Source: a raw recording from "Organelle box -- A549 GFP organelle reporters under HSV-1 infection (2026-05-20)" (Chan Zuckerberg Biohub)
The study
Live A549 human lung adenocarcinoma cells, each well carrying one GFP-tagged organelle marker, are left uninfected or infected with mCherry-tagged herpes simplex virus 1 (HSV-1) at MOI 3 and filmed on a spinning-disk confocal.

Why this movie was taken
It is one of 16 infected fields with the GOLGA2 marker; 9 uninfected fields (well A2) are the comparison. The collection pairs organelle, phase, virus and DNA signals in the same cells; this field was not chosen for what it shows. Top left: GFP-GOLGA2 (Golgi apparatus), a maximum projection that may not span the cells' whole depth. Top right: label-free phase reconstructed from brightfield, one plane. Bottom left: viral mCherry, which fills infected cells, one plane. Bottom right: Hoechst (DNA), one plane. 0.349 µm per pixel. Eight frames, at 0, 3, 6, 9, 12, 15, 18 and 21 h after virus was added; cells can move, divide or detach unseen between frames. Fluorescence is reduced in size, with gamma 0.7 and fixed contrast; the brightest parts can saturate. Bleaching, drift and focus are uncorrected. Fields of one well may overlap and are not independent replicates.

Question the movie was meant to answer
Over 21 h after virus addition, do the Golgi marker, cell shape, nuclei and viral mCherry signal change, and if so when and in which cells?

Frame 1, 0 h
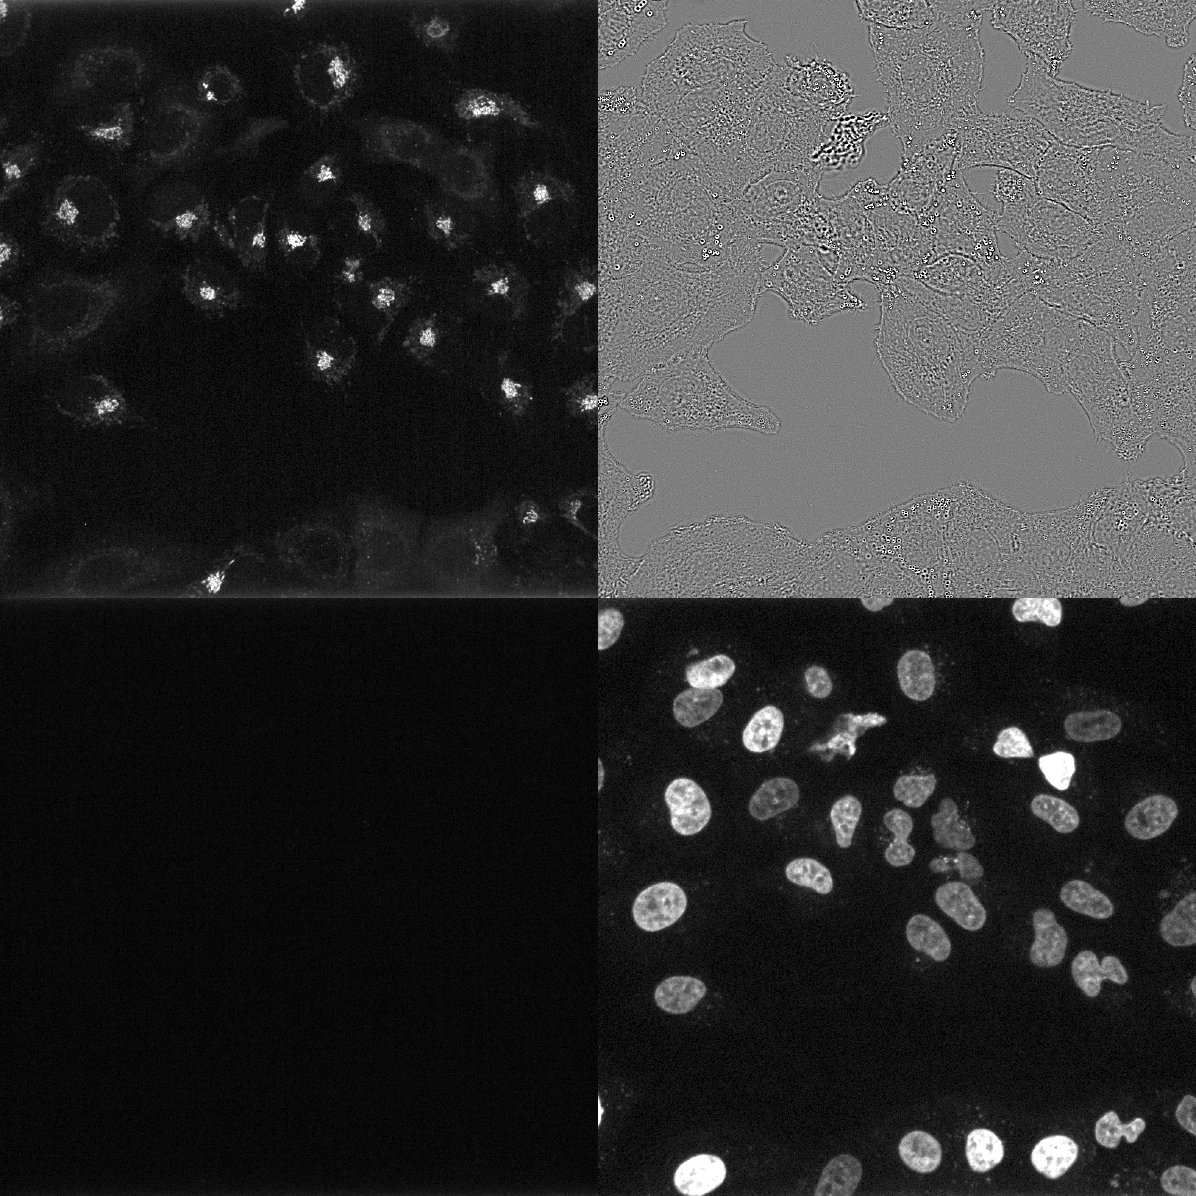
These A549 cells are lung epithelial carcinoma cells, and at 0 h they are in their baseline state. GOLGA2 (GM130) is a cis-Golgi matrix protein that helps tether vesicles and link stacks into a ribbon. Dynein and microtubules normally gather that ribbon beside the nucleus, near the centrosome. Most cells here show this arrangement, with one compact GOLGA2 cluster against the nucleus and a few scattered puncta. Others have only a faint perinuclear haze, probably because they express little of the tag or their Golgi lies outside the projected depth.

HSV-1 is known to deliver its genome to the nucleus, replicate there, and then use Golgi/TGN-derived membranes for envelopment and glycoprotein traffic. In other cell types it disperses the Golgi, so this marker tests whether and when that happens here. Viral mCherry is still at background in every cell, as expected before viral genes are expressed; this cannot show which cells have taken up virus.

The cells are flat and spread in sheets around an open gap. Most nuclei are oval with textured chromatin, but several are lobed or dumbbell-shaped, and two neighbours are compact and bright. One shrunken, refractile cell with ragged DNA already looks dead or dying. These abnormalities precede any plausible viral effect, so they must not be credited to infection later.

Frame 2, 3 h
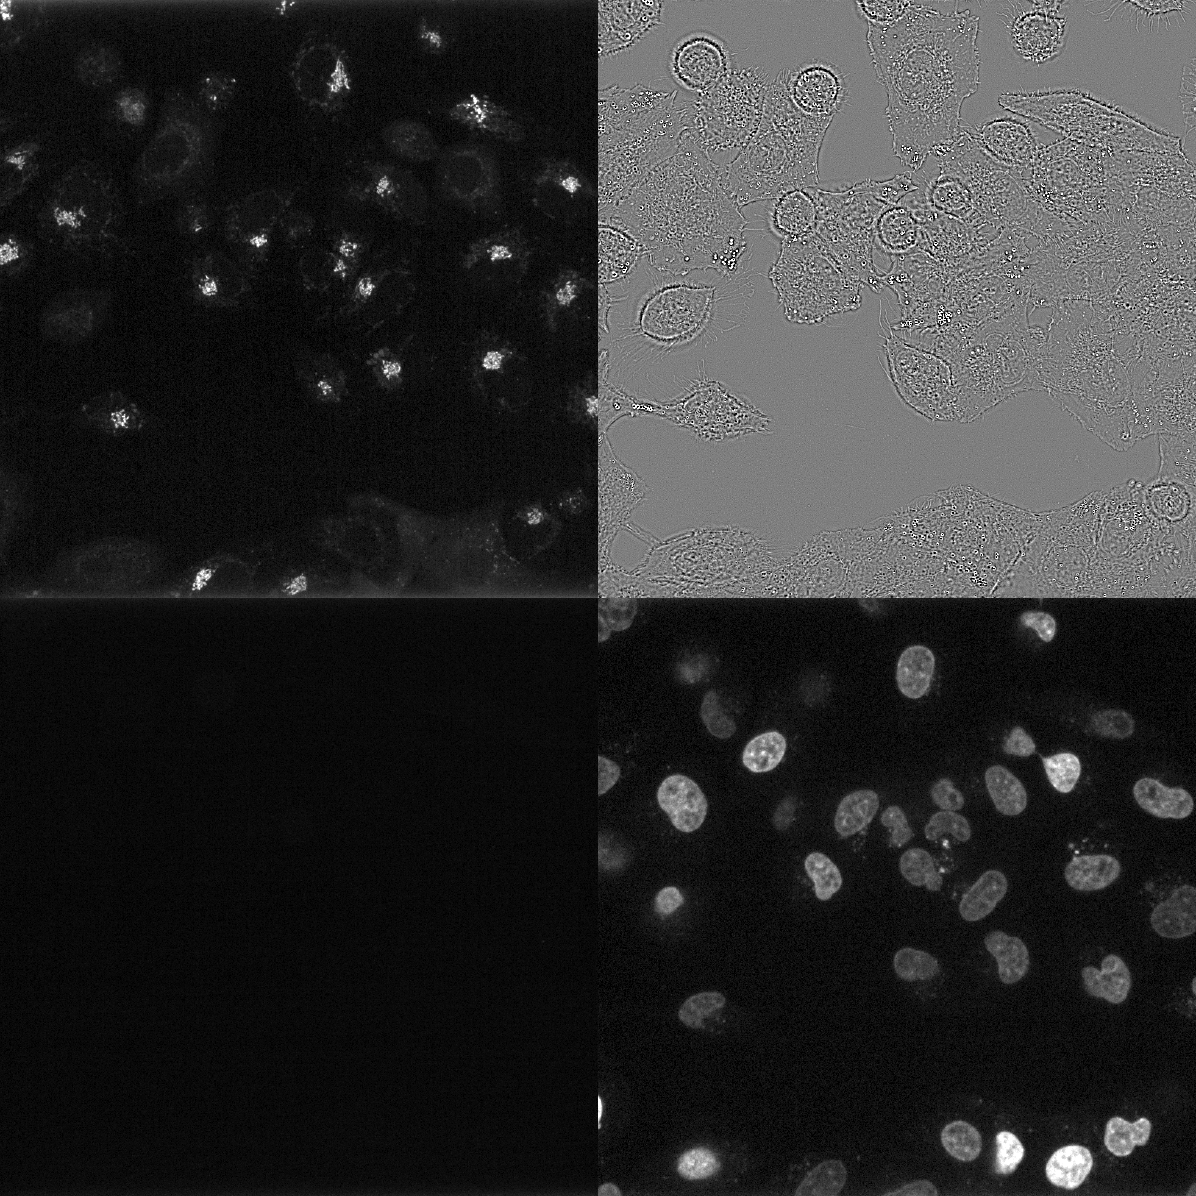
Some cells are now pulling off the substrate while their neighbours stay flat. About ten have become round or domed, and one at the edge of the gap has contracted, leaving a halo of retraction fibres where its adhesions still hold. Its nucleus has a much smaller outline. Several rounded cells have dim, blurred nuclei, probably lifted out of the single plane; none shows clear mitotic chromosomes, so division is an unlikely general cause.

Flat cells mostly keep one compact juxtanuclear GOLGA2 cluster. In two rounded cells, the marker is dimmer and reduced to small puncta, suggesting fragmentation or the changed geometry.

Viral gene expression is just becoming detectable. Two rounded cells carry a trace of diffuse mCherry barely above background, and one of them is a cell with GOLGA2 puncta; the rest, including the haloed cell, show no convincing signal. Uninfected fields at the same time stay spread, with almost no rounded cells, and keep compact clusters. That favours early infection, before most reporter signal, over a stress common to all wells, although the infected and uninfected cells are in different wells.

The ragged dead cell is gone, probably detached. The compact bright nuclei are now visibly joined by a thin DNA strand, so they are probably daughters with a chromatin bridge.

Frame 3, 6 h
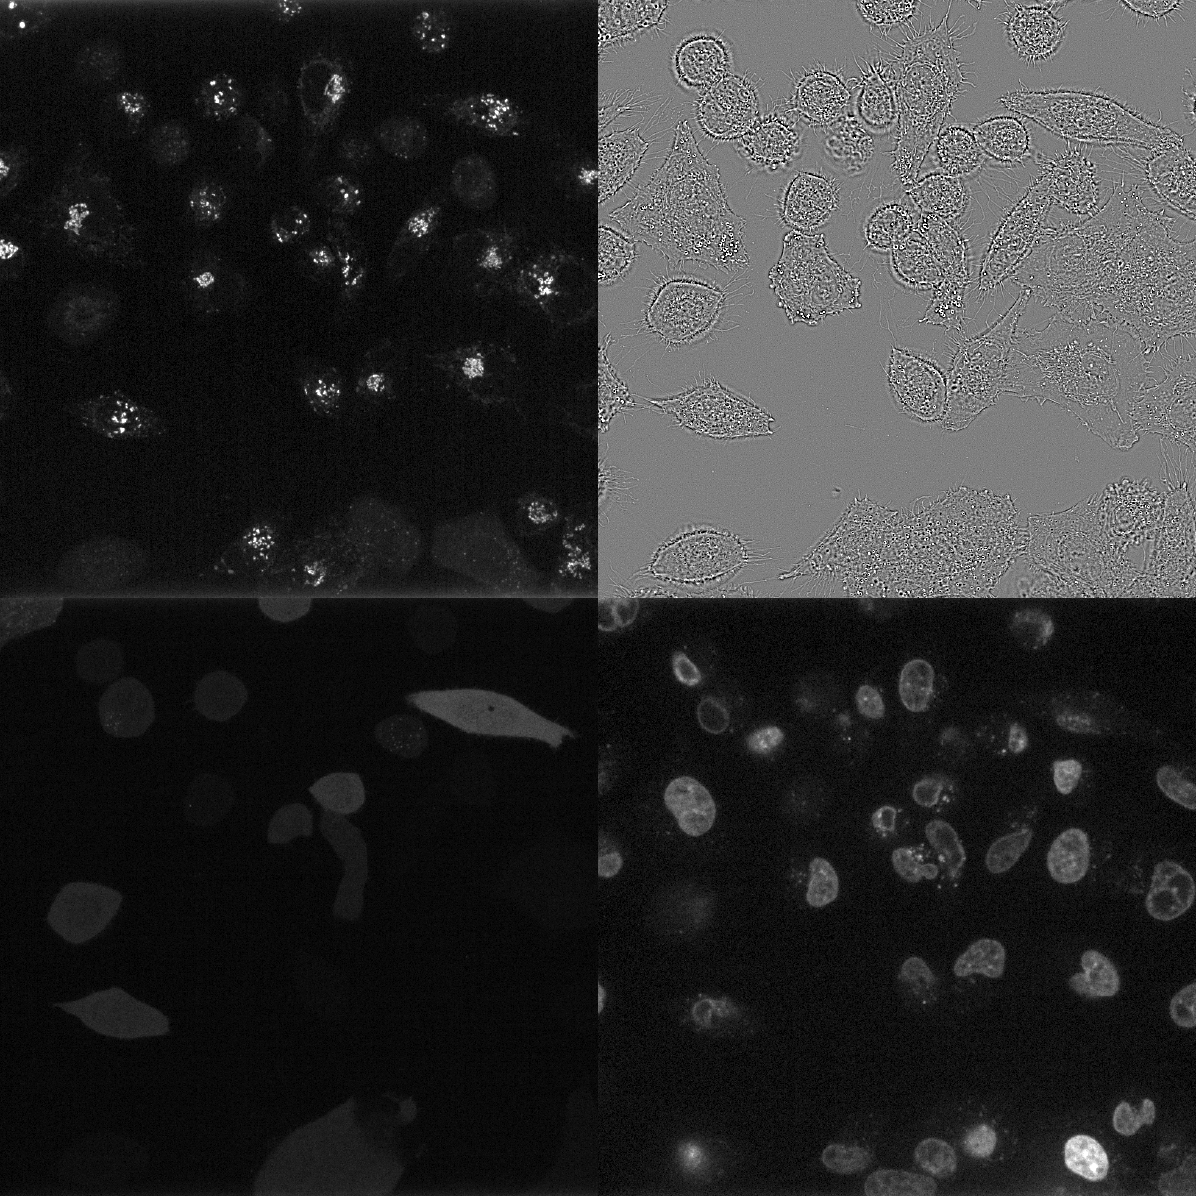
Infection has now reached strong viral gene expression, but out of step between cells. Viral mCherry fills about twenty cells at very different levels, roughly half of them only weakly, and is brightest in a contracted spindle-shaped cell; other neighbours remain at background. A few positive cells already contain small mCherry puncta. Several mCherry-positive nuclei have changed from textured ovals to a thin Hoechst rim around a dim interior. In HSV-1 infection, replication compartments are known to push host chromatin to the nuclear edge [PMC5378911], the likely cause here. The rim is already plain in a large flat cell whose mCherry is barely detectable, so nuclear remodelling can precede strong reporter signal.

GOLGA2 ribbons have broken into separate puncta in several positive cells, including the spindle cell. Flat, negative cells often keep compact clusters, but some cells without clear mCherry also show fragmentation, so the reporter may lag behind infection or rounding may contribute.

Contraction has spread, opening gaps and leaving retraction fibres. The haloed cell from 3 h and several others rounded then are now positive, strengthening early infection as a cause. Rounding is not simply tied to reporter level, however: one large positive cell remains flat.

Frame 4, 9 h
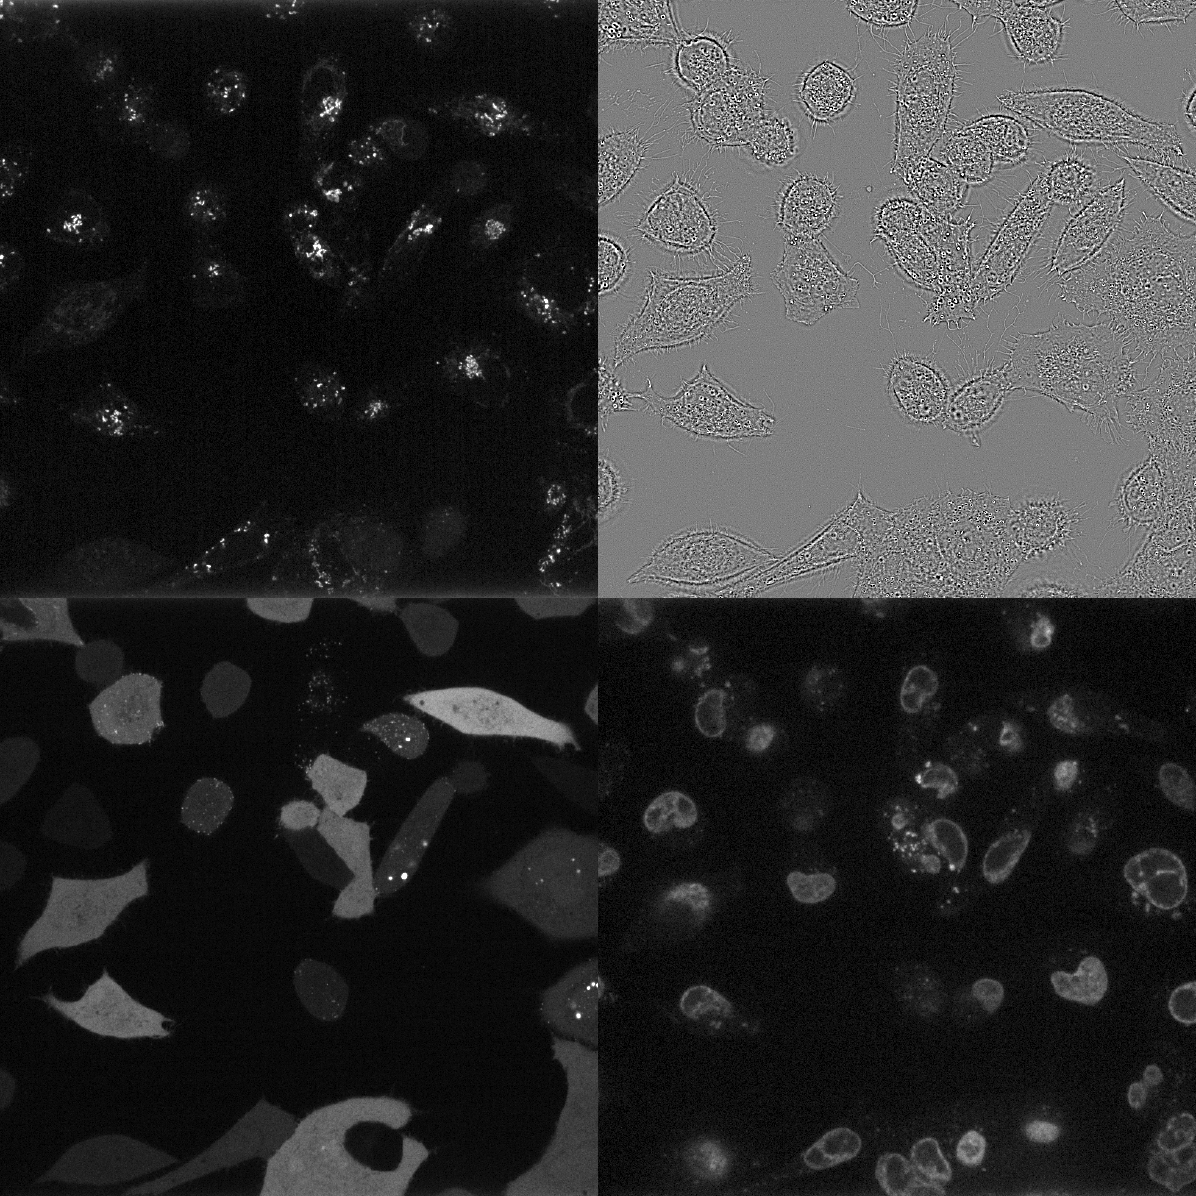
Viral expression now reaches most of the field: mCherry has risen in cells already positive at 6 h and appeared in many that were negative. Differences in level still suggest staggered viral gene expression.

Nuclear remodelling runs ahead of strong reporter signal. The large flat cell at the left has contracted, with retraction fibres, and its textured nucleus now has marginated chromatin around dim compartments, yet its mCherry is faint. The tall upper cell shows the same change with no diffuse signal filling its outline: its nucleus has become rimmed and divided into dim compartments while its GOLGA2 is still one juxtanuclear cluster. A flat cell whose nucleus was already hollow at 6 h, when its mCherry was barely detectable, is now clearly positive, supporting reporter lag.

GOLGA2 fragmentation is more widespread, but not uniform: an elongated positive cell keeps a loose juxtanuclear cluster, and a flat negative cell keeps a compact one. Contraction is partly reversible, since a rounded positive cell has re-extended into a polygon.

More cells now carry bright mCherry puncta, including the tall cell, which has little else. These could be reporter aggregates, endocytosed material or virus-associated structures; this marker cannot distinguish them.

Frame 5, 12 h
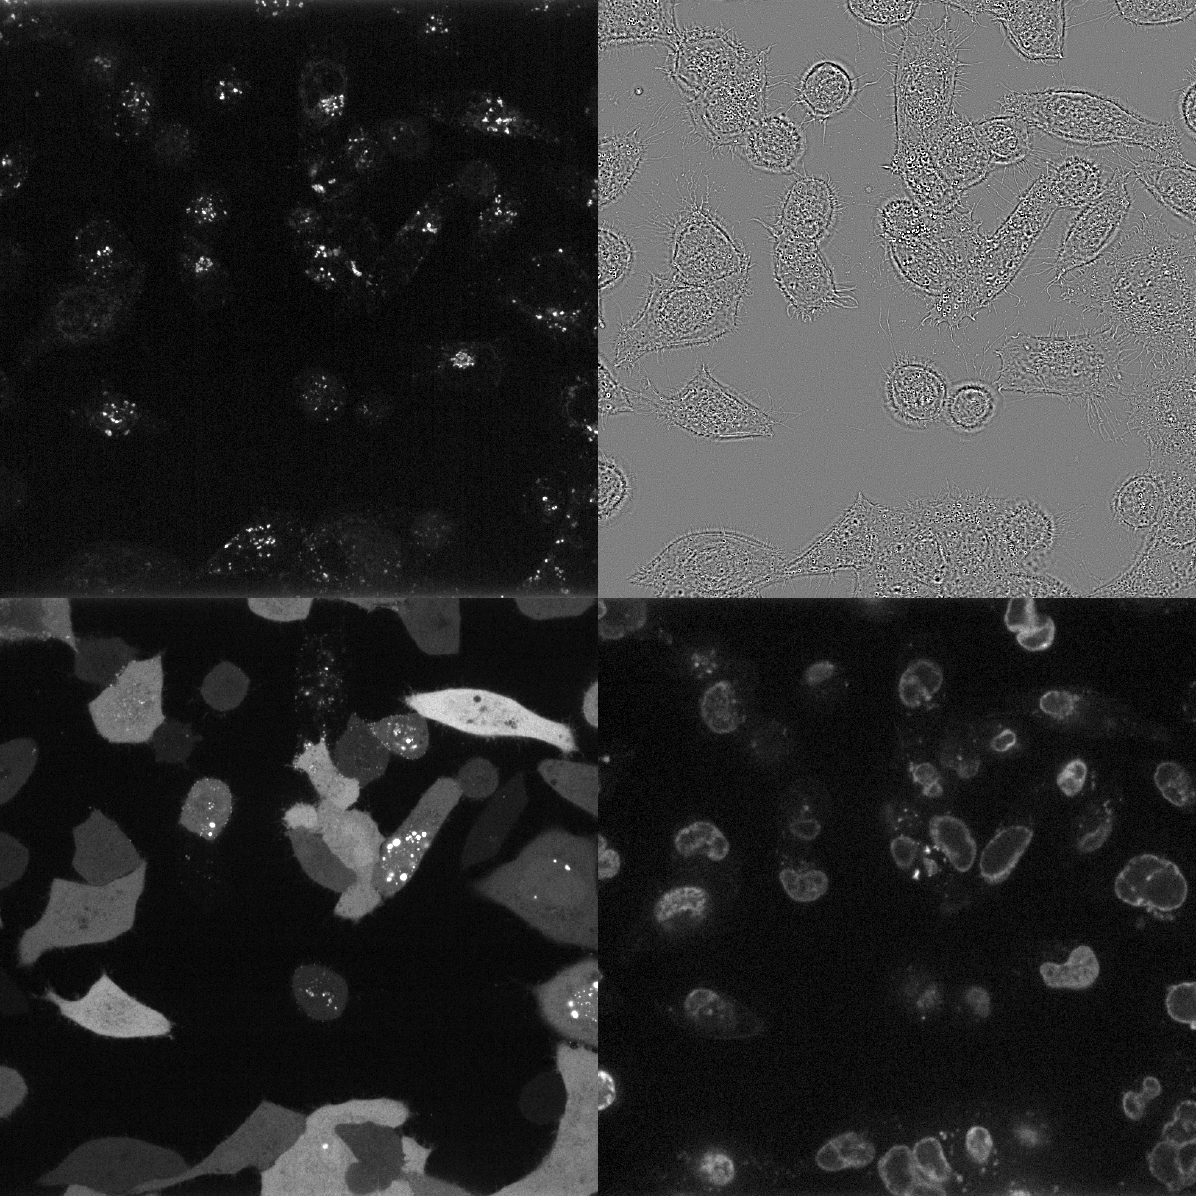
Viral gene expression is still recruiting cells. Several that were negative or barely positive at 9 h now carry diffuse mCherry, including the cell nestled against the large bright cell at the bottom. A few, including the tall upper cell, still show no clear diffuse signal. Two of these are probably infected all the same: the tall cell keeps its compartmented nucleus, and the lower cell of the stacked pair left of centre now has dim compartments inside a chromatin rim. Both still hold their GOLGA2 clustered, so visible nuclear change precedes Golgi dispersal in them.

Elsewhere Golgi breakdown follows infection: as the left-hand cell beside the large polygon gains mCherry, its GOLGA2 cluster becomes dim, scattered puncta, and the elongated positive cell's loose cluster shrinks to a small bright remnant among puncta. The negative, textured-nucleus cell to the right keeps a compact one despite retracting, so retraction alone need not disperse the Golgi. A small negative cell in the gap, however, rounds as its GOLGA2 fades, through early infection, stress or altered geometry.

Bright mCherry puncta multiply and enlarge in moderately positive cells, yet the brightest spindle cell lacks them and instead has mCherry-excluding, probably vacuolar, spaces. Reporter concentration alone therefore does not explain the puncta. In the tall cell, uptake from neighbours remains possible.

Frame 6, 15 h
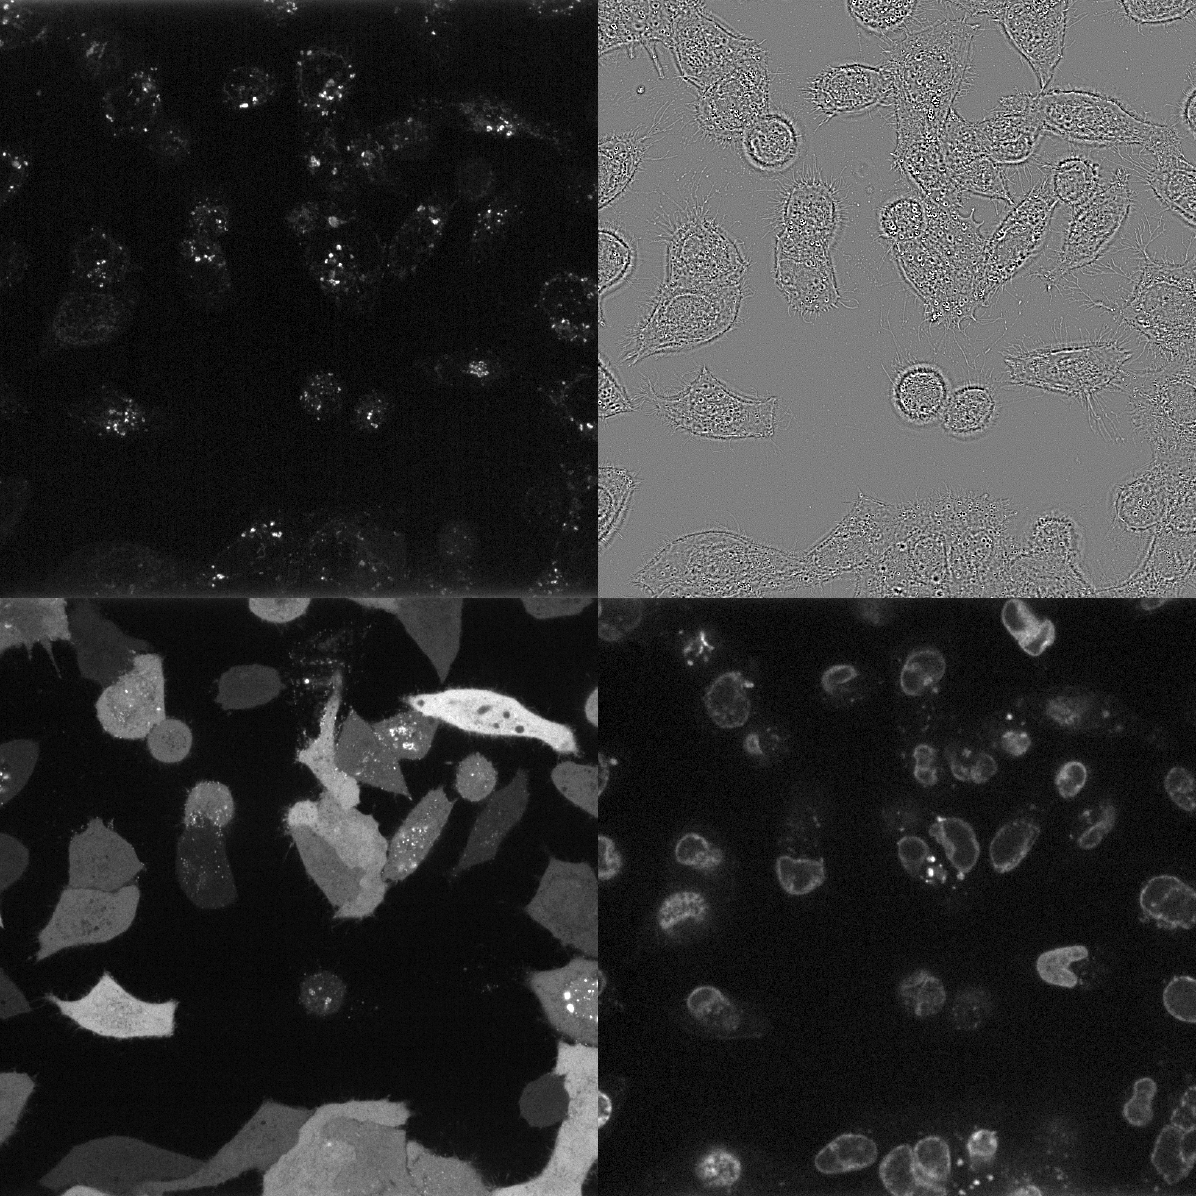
Late-reporting cells are catching up, and Golgi dispersal continues even where the reporter stays low. The lower cell of the stacked pair left of centre and the slender cell at the right gain diffuse mCherry, and the cell nestled at the bottom approaches its bright neighbour. In the lower stacked cell, GOLGA2 splits as mCherry appears, one interval after its nucleus changed. The tall upper cell has only mCherry puncta and a weak, uneven haze, yet its GOLGA2 cluster has now split into puncta around a nucleus that was already hollow. This favours infection with weak or delayed reporter expression. The horseshoe-nucleus cell remains negative and keeps its GOLGA2 cluster while retracting further.

The small negative round cell in the gap shows brighter GOLGA2 puncta again, so its earlier fading was probably largely geometric rather than marker loss.

Cell shape is still changing both ways: the large right-hand cell contracts, while a weakly positive round cell near the top re-elongates although its Golgi has been in puncta since early infection, so regained spreading does not mean a restored Golgi. In a weakly positive, spreading cell at the upper left, Hoechst signal is now in bright separate clumps, possibly collapsed chromatin.

mCherry puncta are dynamic: the elongated cell's large ones give way to smaller ones, through breakup or movement out of plane. The brightest spindle cell's mCherry-excluding spaces enlarge, consistent with progressive vacuolation.

